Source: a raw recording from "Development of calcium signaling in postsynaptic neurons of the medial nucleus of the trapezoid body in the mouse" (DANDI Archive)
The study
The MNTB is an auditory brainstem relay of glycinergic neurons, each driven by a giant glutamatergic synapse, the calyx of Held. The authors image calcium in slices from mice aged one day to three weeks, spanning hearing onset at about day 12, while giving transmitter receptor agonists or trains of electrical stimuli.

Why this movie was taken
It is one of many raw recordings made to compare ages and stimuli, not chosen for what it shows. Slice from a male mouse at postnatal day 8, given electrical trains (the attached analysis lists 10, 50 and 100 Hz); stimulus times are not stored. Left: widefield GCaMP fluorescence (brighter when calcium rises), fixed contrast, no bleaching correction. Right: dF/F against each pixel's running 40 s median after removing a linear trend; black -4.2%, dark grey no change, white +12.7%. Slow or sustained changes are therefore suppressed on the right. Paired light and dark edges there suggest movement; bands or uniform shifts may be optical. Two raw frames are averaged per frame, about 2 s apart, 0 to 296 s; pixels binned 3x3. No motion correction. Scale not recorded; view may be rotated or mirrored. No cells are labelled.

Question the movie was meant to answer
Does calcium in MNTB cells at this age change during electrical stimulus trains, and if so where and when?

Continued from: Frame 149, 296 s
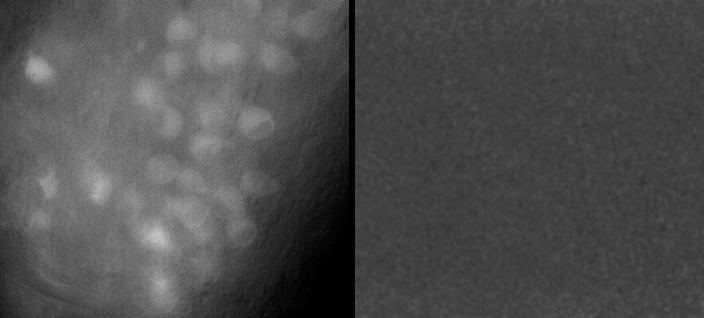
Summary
MNTB principal neurons are normally driven by the calyx of Held; in this P8 slice, electrical trains probably replaced the missing cochlear bursts. The cells were quiet until 58 to 60 s, when one outer soma raised calcium for 6 to 8 s, with a diffuse patch beside the bright lower neuron. At 120 s the outer cell responded about seven times more strongly, its process included, together with an upper patch and a soma-sized site above the bright lower neuron. Calcium stayed high until about 124 s, then fell steeply, with a tail in the outer cell to about 138 s. The same sites responded at 178 to 180 s, the lower one dropping out first and the outer cell recovering by about 198 s. No comparable response followed near 240 s.

The tissue between cells rose by about 2, 9 and 7% in the three events and decayed with the same time constant as the outer cell each time, about 2 s after the first and 5 s after the others. This is probably neuropil and out-of-focus cells; lighting jitter is about 1% or less. Three smaller, slower rises came outside this rhythm, each at a single site. Raw fluorescence, including that of the very bright cells, dims slowly over the movie, plausibly bleaching. Calcium's entry route is unknown.

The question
Yes for whether, where and when; only probably for the cause. Calcium rises clearly in the outer soma (58 to 64 s, 120 to 138 s, 178 to 196 s), and less strongly in the upper patch and the site above the bright lower neuron (120 to 128 s for both; from 178 s to about 190 s in the upper and 184 s in the lower), with the tissue rising each time. Most outlined somata show no signal of their own beyond the haze. The roughly 60 s spacing, repeated sites and shared onset make trains the probable cause, but stimulus times are missing, so neither that link nor the frequency of each response is established. Optical bands, 2 s averaging and out-of-focus light could hide small responses near the margins.

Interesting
1. Few cells respond, and the same sites return. The train may reach only a few intact calyces, or other cells may respond below detection. In neonatal rodents in vivo, about one in three of the strongest inputs was not reached by electrical stimulation of the trapezoid body (8 of 22, PMC7689866), so incomplete recruitment is plausible. Repetition is fairly certain, the cause is not. Moving the electrode, then applying glutamate to show which silent cells can respond, would test this.

2. The lower site stayed high with the outer cell from 120 to 124 s, but after the 180 s peak it halved within 2 s and was nearly lost by 186 s. Its calyx or spikes may have failed during a faster train, or it may have cleared calcium faster. Confidence is low, from one comparison. Paired recording with imaging at known, shuffled frequencies would test it.

3. Single sites also show slow rises that no train explains: a central soma from about 164 s, peaking near 180 s and gone by about 206 s; the upper patch from about 234 s; and the lower site from about 248 s. They are mostly hidden by the running baseline and show in raw fluorescence against the haze. The central one fills the cell's outline without movement, so confidence is fairly high; the other two are smaller. In striatal slices, similar slow events persist without spikes and depend on metabotropic receptors and stores (PMC3893197); whether that applies here is a guess. Blocking spikes, then stores, in unstimulated slices would test it.

